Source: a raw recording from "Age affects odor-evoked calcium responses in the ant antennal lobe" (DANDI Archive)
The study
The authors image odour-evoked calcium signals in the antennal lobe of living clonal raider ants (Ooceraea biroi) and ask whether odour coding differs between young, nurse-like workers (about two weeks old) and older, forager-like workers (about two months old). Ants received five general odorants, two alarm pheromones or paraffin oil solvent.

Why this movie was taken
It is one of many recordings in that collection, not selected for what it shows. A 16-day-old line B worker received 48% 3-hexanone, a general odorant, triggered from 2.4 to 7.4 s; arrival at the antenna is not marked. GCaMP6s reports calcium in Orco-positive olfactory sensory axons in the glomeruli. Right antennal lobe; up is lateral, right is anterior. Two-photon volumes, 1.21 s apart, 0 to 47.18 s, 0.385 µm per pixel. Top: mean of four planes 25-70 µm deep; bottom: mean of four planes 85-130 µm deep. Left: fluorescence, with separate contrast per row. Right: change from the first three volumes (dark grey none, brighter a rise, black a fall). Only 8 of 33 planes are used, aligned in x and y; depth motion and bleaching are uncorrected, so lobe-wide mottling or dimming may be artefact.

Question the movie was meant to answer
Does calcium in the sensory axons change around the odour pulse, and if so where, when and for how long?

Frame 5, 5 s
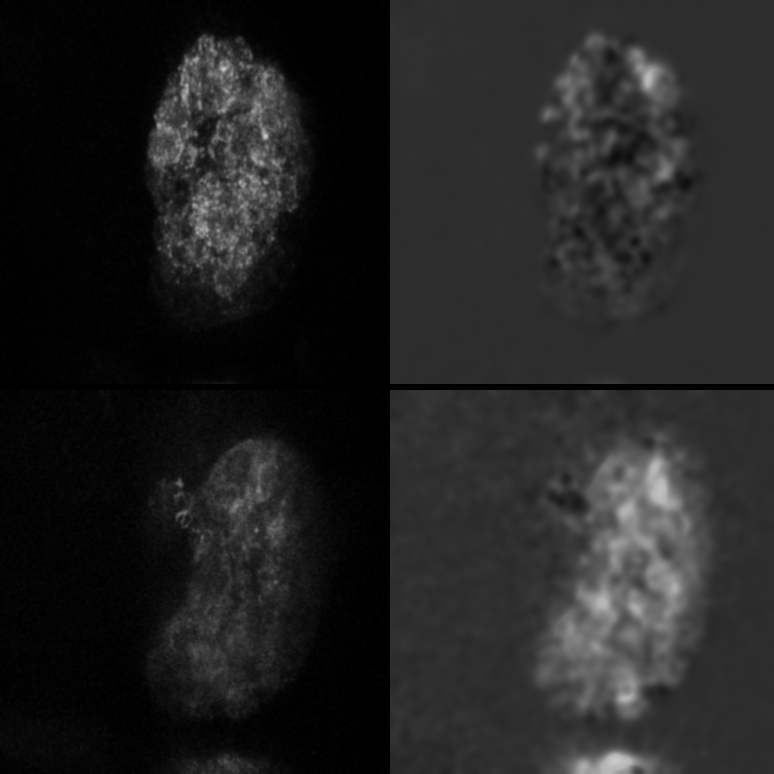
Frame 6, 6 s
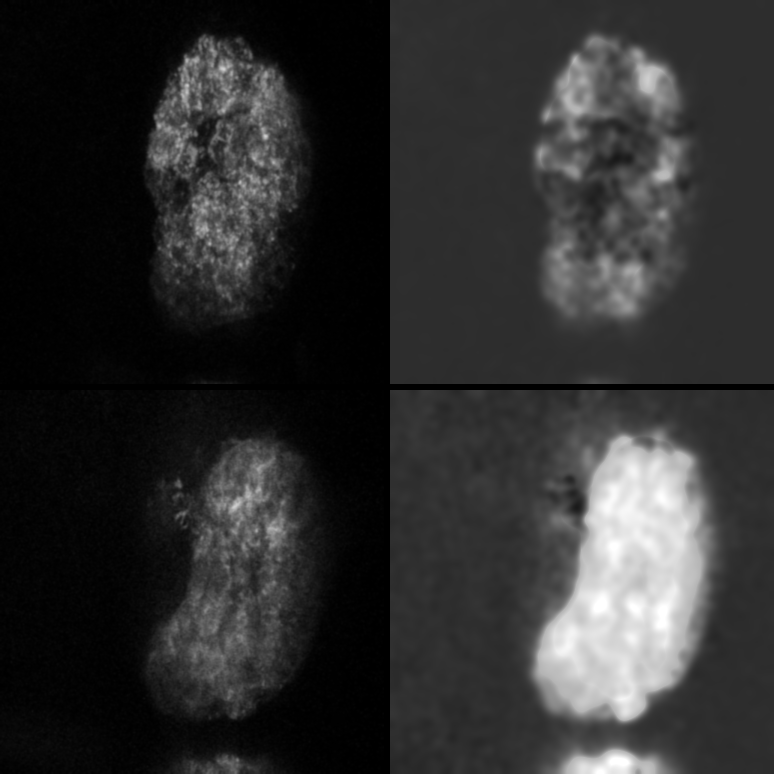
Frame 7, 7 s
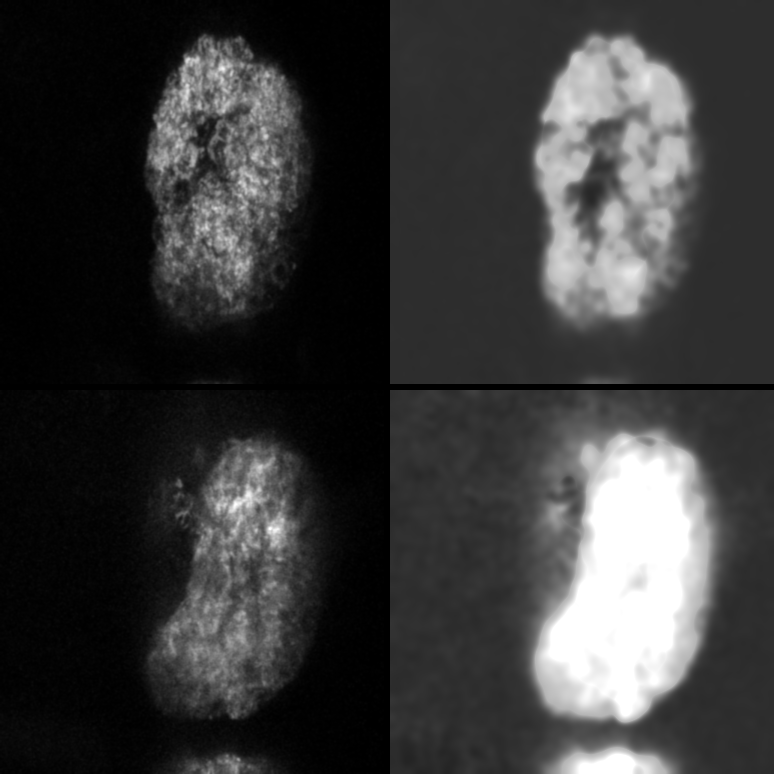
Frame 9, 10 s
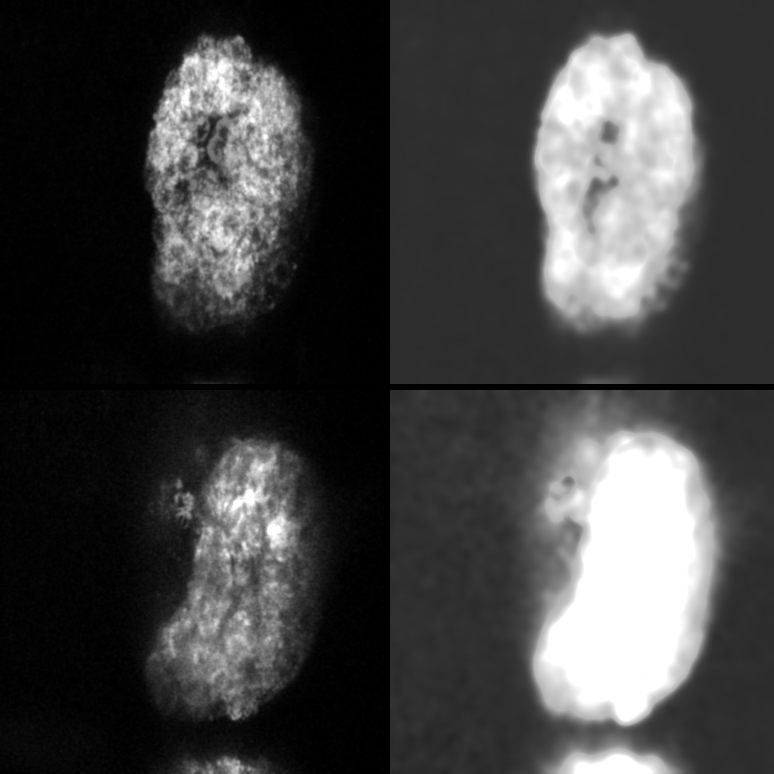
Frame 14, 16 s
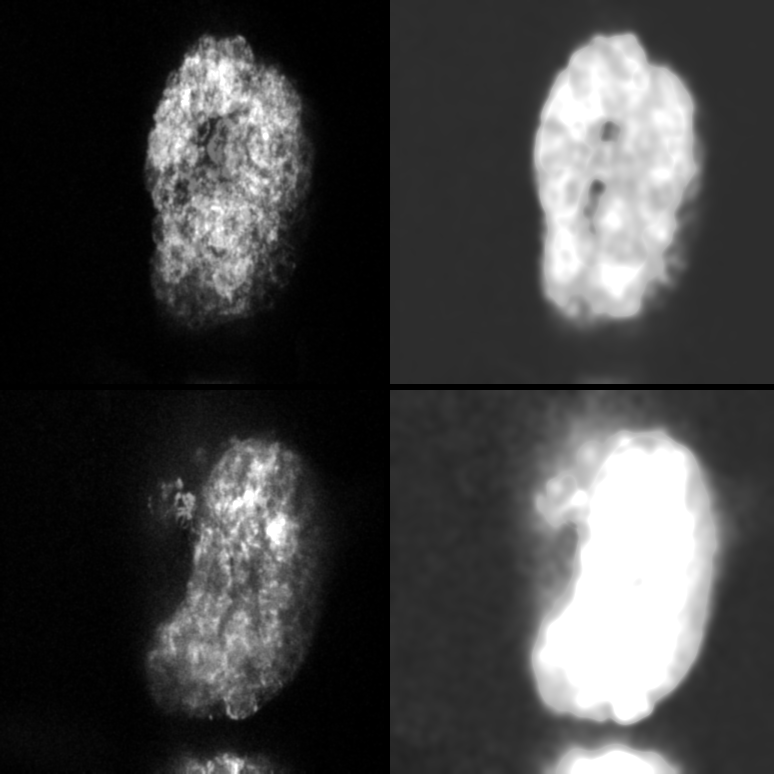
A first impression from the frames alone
A general odorant recruits nearly the whole lobe rather than a sparse set of glomeruli. Seen: the deep rise is patchy at 4.8 s but fills the lobe to its boundary by 6 s, reaching about 5 times rest; the shallower planes follow to about 2.8 times. Established: earlier imaging in this species is generally described as sparse, with few glomeruli per odorant. Inference: 48% 3-hexanone may exceed receptor selectivity. Alternatively, depolarization may spread between axons (extracellular potassium, ephaptic or lateral coupling), or the ketone may act non-specifically on membranes. Out-of-focus light could also fill gaps between truly active glomeruli. The notes explain breadth only by many receptors being opened.

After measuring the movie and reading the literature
Strong 3-hexanone lights up most of ant lobe
In three young clonal raider ants, a concentrated puff of 3-hexanone raised calcium in sensory nerve endings across most or all of the deeper part of the smell centre seen in depth-averaged images, a breadth at this dose that the authors already reported.

The decisive test, segmenting glomeruli in all 33 planes, could not be run, nor could solvent, a lower dose, or a receptor mutant be checked. What follows counts patches of depth-averaged image, not glomeruli.

In this 16-day-old worker, strong 3-hexanone raised calcium over the whole imaged lobe. Only 16% of deep pixels exceeded a 50% rise at 4.8 s, but 94% did at 6.0 s; the deep mean peaked at 5.1 times rest and the shallow at 2.8. All 168 deep and 163 shallow tiles rose by more than 20%. The shallow centre also rises, later and less.

The deep response was broad in 4 of 4 young 3-hexanone movies from three ants. The shallow one was broad in 3 of 4; in the remaining ant only 47 of 113 tiles responded, with separate glomerulus-like patches. The same ant given 48% propionic acid showed 0 of 119 shallow and 1 of 184 deep tiles, and an old ant given alarm pheromone showed 6 of 146 deep tiles, so the measure can see a sparse response.

Averaging could exaggerate breadth. A column looks active if any of its four planes is; 36 of 36 active glomerulus-sized columns leave room for about half the glomeruli in a plane to be silent. Fine contrast also dropped at the peak in 7 of 8 panels, as partial blur would cause. But averaging cannot easily turn a few active glomeruli into 167 of 168 deep tiles more than doubling. So the response is not sparse, yet 'nearly every glomerulus' is unproven.

The source paper reports this breadth for 48% 3-hexanone in young ants, too broad to count glomeruli. The sparse coding it describes is for alarm pheromones. There is no conflict to explain.

The cause is untested. Many receptors opened at low affinity is the simplest inference, in line with recruitment by dose in bees. Coupling between sensory neurons is a rival; the paper mentions gap junctions in ant sensilla only for ageing. Timing is suggestive: deep led shallow by 0.8-1.3 s in 3 of 4 recordings, more than scan order allows, and shallow rim led centre in those three. But the fourth recording was reversed by 0.24 s, no flat front fits, and sensitivity gradients or lobe shape could give the same order. One ant added a lobe-wide step 3.5 s after the trigger ended, which may be late odour. The finding is real, and already published.

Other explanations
1. Spread between sensory neurons (gap junctions, ephaptic, extracellular potassium), as a major contributor: about 20%. For: deep half-rise precedes shallow in 3 of 4 recordings (2 of 3 ants) by 1.01, 0.78 and 1.29 s; scan order within a volume can shift them by at most about 0.44 s (inference). In those three, the shallow rim leads the centre by about 0.35-0.55 s at half-rise; neighbouring tiles share timing. Against: the fourth recording is reversed (shallow 5.32 s, deep 5.56 s), within the scan-order uncertainty; no flat front (r2 at most 0.07); shared timing also follows from glomeruli larger than a tile.
2. Non-specific action of the ketone on membranes: about 10%. No test available.
3. Depth averaging and out-of-focus light making a partial response look complete: under 5% as the sole cause of breadth, but likely (about 60%) to exaggerate it. For: four planes averaged, and fine contrast falls in 7 of 8 panels. Against a few glomeruli alone: 167/168 deep tiles more than double, and the change falls off within micrometres of the edge.
4. Motion, bleaching or display as the cause of the rise: under 2%. They do affect late values: the repeat's shallow mean ends at 0.67 of rest, and propionic acid drifts to 0.84.

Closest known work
Nearest: PMC11265976 (opened; source). Same odour, dose, age, indicator and breadth. Left over: only the order of recruitment, seen in 3 of 4 recordings, which the passages I read do not describe.
PMC3474990 (opened at passages): bee lobe recruits more glomeruli with dose and would be expected to saturate with unspecific responses at extreme intensity. Same principle; other species and doses.
PMC2841603 (opened at passages): Camponotus ant, 11 aliphatic odours including ketones, particular glomerular clusters; second-order neurons, not sensory axons.
PMC10334690 (tried, not in the open collection): prior study of sparse coding, known here only by citation.
PMC6157317 (not opened, search excerpt): over 100 neurons per ant basiconic sensillum.
PMC13733831 (almost no text available): spontaneous activity in developing ants; no match.

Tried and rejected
Saturated change panels for amplitude: replaced by linearised fluorescence. Flat travelling wave: r2 at most 0.07. Lateral blur as sole cause: rejected, but my earlier reading of preserved texture was too favourable, since contrast fell in 7 of 8 panels. Deep-before-shallow as a general rule: rejected, 3 of 4 recordings. General airflow or motion response: rejected by propionic acid in the same ant. Searches on spreading depolarization in insect lobes and high-dose axon responses: nothing directly comparable. The mask for rec_16035649 covers only the visible part of a tilted lobe, so its fractions are rougher.

